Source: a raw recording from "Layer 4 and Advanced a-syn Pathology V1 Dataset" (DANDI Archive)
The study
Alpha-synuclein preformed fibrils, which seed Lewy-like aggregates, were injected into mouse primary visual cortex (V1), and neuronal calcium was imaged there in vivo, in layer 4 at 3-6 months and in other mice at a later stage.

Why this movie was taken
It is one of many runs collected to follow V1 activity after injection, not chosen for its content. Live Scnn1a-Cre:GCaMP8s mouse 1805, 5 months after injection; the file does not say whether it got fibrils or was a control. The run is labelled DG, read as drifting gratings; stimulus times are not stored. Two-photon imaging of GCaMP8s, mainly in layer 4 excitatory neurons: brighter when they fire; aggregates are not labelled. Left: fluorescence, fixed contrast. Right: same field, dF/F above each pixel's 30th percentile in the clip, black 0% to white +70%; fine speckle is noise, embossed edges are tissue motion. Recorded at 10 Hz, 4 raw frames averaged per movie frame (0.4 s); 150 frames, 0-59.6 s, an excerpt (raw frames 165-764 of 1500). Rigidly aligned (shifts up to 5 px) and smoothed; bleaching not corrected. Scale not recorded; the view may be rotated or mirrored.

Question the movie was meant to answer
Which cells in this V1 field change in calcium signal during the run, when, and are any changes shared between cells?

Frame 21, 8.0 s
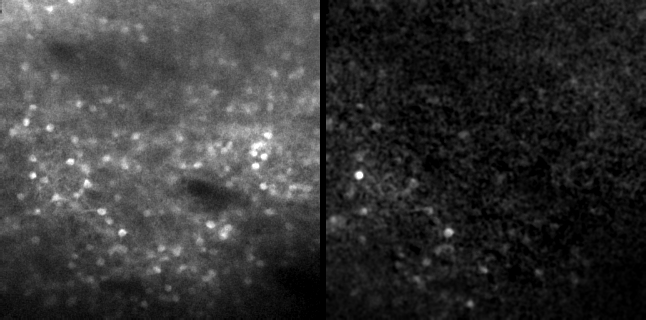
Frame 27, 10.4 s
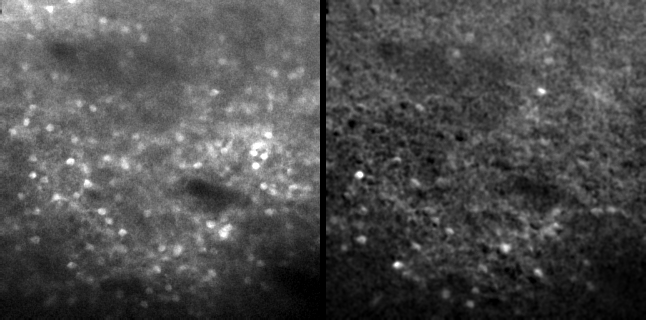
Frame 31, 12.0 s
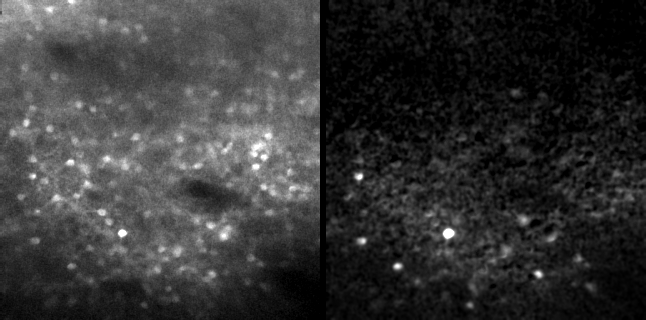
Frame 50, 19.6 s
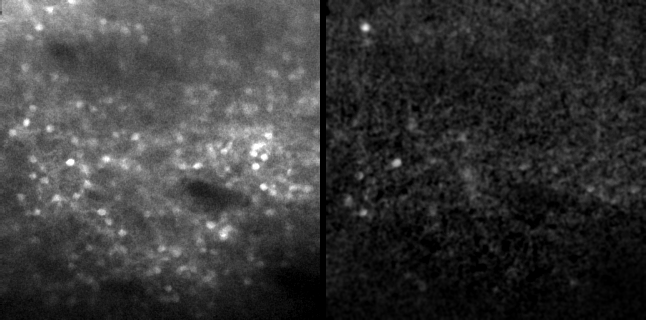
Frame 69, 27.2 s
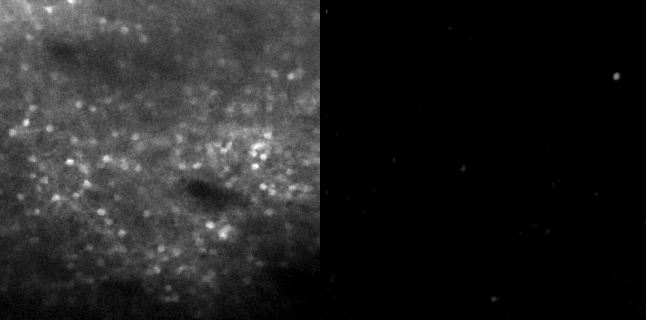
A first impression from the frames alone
Sparse and lower tissue take turns within the 4 s cycle, split nearly parallel to the image rows. The frames show the sparse tissue raised while the lower tissue is dark at 6.8, 10.0, 42.4 and 50.8 s (about 2-2.8 s into a 4 s cycle). The reverse holds at 12.0, 23.6, 44.0 and 56.0 s (about 3.6-0 s into it), with exceptions such as 16.8 and 49.6 s. One reading is neural: a slanted plane crossing layers, or retinotopic patches, responding to different phases such as grating onset and blank. Another is technical: the border runs close to the image rows, so a fast periodic brightness or motion signal near the 10 Hz frame rate could alias to a slow rhythm whose phase depends on row. Mouse heart rate can approach 10 Hz, and a fixed instrument source could recur across mice. Proportional rises over vessels leave this open, but a bowed border at 44.0 s and selective somata on the same beat argue against a purely technical cause.

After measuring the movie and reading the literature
Visual cortex regions brighten together but unequally
In this mouse visual cortex recording the upper and lower tissue mostly brighten together on a shared four-second beat, with the upper part stronger, and truly opposite changes fill only 11 of 150 frames.

"Take turns" does not hold as stated. Top and bottom tissue correlate at 0.73, one shared mode carries 78% of the variance, and opposite changes beyond 3% occupy 11 of 150 frames. On the 4 s beat the top is about twice the bottom with no significant phase difference (30 degrees, -6 to 81); an injected antiphase rhythm would have been detected. The right-hand panel, which clips below-baseline values to black, exaggerates the contrast.

A narrower claim survives. Six of the eight named frames are extreme in the stated direction, and the top-bottom difference folds on 4 s (p about 0.003), with the stated sign in 12 of 15 cycles; the first seven cycles alone do not show it. It is not merely a scaled copy of the shared trace.

The global beat is significant in 5 of 6 movies, from four mice, and is best read as the stimulus cycle; without a log this is inference. The difference is locked to it in 3 of 6 movies, two of them from this mouse, and in the other of these the bottom is the stronger half. That argues against a fixed instrument pattern. A fast signal aliased by the 10 Hz scan would give a row-phase ramp near 300 degrees or more in injected controls; observed ranges reach about 70. Scan timing is too small.

The cause of the imbalance is untested. Brightness behaves nearly as a common gain: soma-scale contrast follows background with slope 0.88, the brightest cells fall between added-background and gain predictions, and vessels change almost in proportion. Shared neuropil and somatic calcium could do this; so could optical path, blood or focus. Motion terms slightly exceed chance in explaining the difference, high and low frames differ in structure, and my similarity test is nearly blind to defocus. Single cells do not help: 25 of 256 keep excess beat power, only 3 of 77 in the stronger upper zone, and 15 of the 25 oppose or lag their background, which over-subtraction could cause.

I favour unequal stimulus-locked background calcium, retinotopic or from a tilted plane, at about 50%, optical or haemodynamic gain about 25%, axial motion about 17%. Grating-driven neuropil that is coherent but slowly varying is published (PMC5519560). Nothing bears on synuclein, since injection status is unknown. The practical lesson is modest: subtract local, not global, background in these movies.

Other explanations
(1) Aliasing of a fast source near a multiple of 10 Hz: about 2%. Injected 9.75, 10.25 and 20.25 Hz sources gave row-phase ramps of -298, +314 and +620 deg (0.25 Hz: 8 deg); observed row-phase ranges are about 40 deg in the main movie and up to about 70 elsewhere, opposite in direction in two runs of one mouse. (2) Scan-row timing: about 3%. The difference correlates 0.22 with the global derivative, so timing explains about 5%. (3) Axial motion on a tilted field: about 17%. In-plane motion has little 0.25 Hz power (0.3-3.8%); image similarity does not track the difference (|r| up to 0.08). Against dismissing it: motion terms explain R2 0.208 of the difference (95% null 0.185), regressing them out lowers its 0.25 Hz share from 16% to 13%, the similarity measure barely sees defocus (0.991-0.998), and high/low frames differ structurally more than 20 random splits (0.017-0.029 against maxima 0.013-0.021; clustered cell activity could do this). (4) Haemodynamic occlusion, laser power or other optical gain: about 25%. Fits the gain-like scaling. PMC12119086 shows grating-evoked GFP decreases, but I read no grating amplitude there; one-frame log changes here of -0.16 to +0.24 seem fast and large for blood (inference). A uniform laser change would not give a regional difference. (5) PMT gain: unlikely; log-variance slope 1.0-1.2 against 2 predicted. (6) Additive light leak: unlikely; changes scale with local brightness, r 0.91-0.95.

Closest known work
Nearest: PMC5519560 (opened, passages): mouse V1 L2/3 neuropil is reliably driven by gratings, highly correlated across the field, with correlation falling slowly with distance. Same: field-wide, stimulus-like, slowly varying background. Differs: L2/3, OGB/GCaMP6s, no fibrils; what is left as new here is only a larger within-field imbalance in one clip, of unproven cause. PMC6971207 (opened, passages): Scnn1a layer 4 neuropil responds to phase-reversing gratings, one-photon endoscope; no regional split in passages read. PMC12119086 (opened, passages): two-photon GFP changes with gratings and locomotion, heterogeneous over cortex and depth. PMC7318612 (abstract in search only): z-motion artefacts. PMC8643497 (opened, passages): alpha-synuclein cortex imaging; passages read do not concern V1 gratings.

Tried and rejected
Fast-source aliasing with injected positive controls; scan-row timing; additive light leak; PMT gain. In-plane motion tested and only partly rejected. Ratio-corrected soma signal, upper minus lower correlation with the difference -0.035 (null -0.057 to 0.047): not locally distinct firing. A fixed-subtraction soma test gave 15-17% of cells at 0.25 Hz, replaced by the robust 10%. The first motion run in a check failed on a software argument and was redone in a check. Could processing produce it? The dF/F clipping exaggerates alternation; 4-frame averaging passes sources near multiples of 10 Hz, but injected ones give far steeper row ramps; 60 s is exactly 15 cycles, so 0.25 Hz falls on one spectral bin, which sharpens the line but does not create it; the half-clip result shows dependence on the excerpt; rigid alignment leaves sub-pixel motion (sd 0.15-0.31 px). Rotation of the shown field is unknown, but column phase is flat too in the main movie.

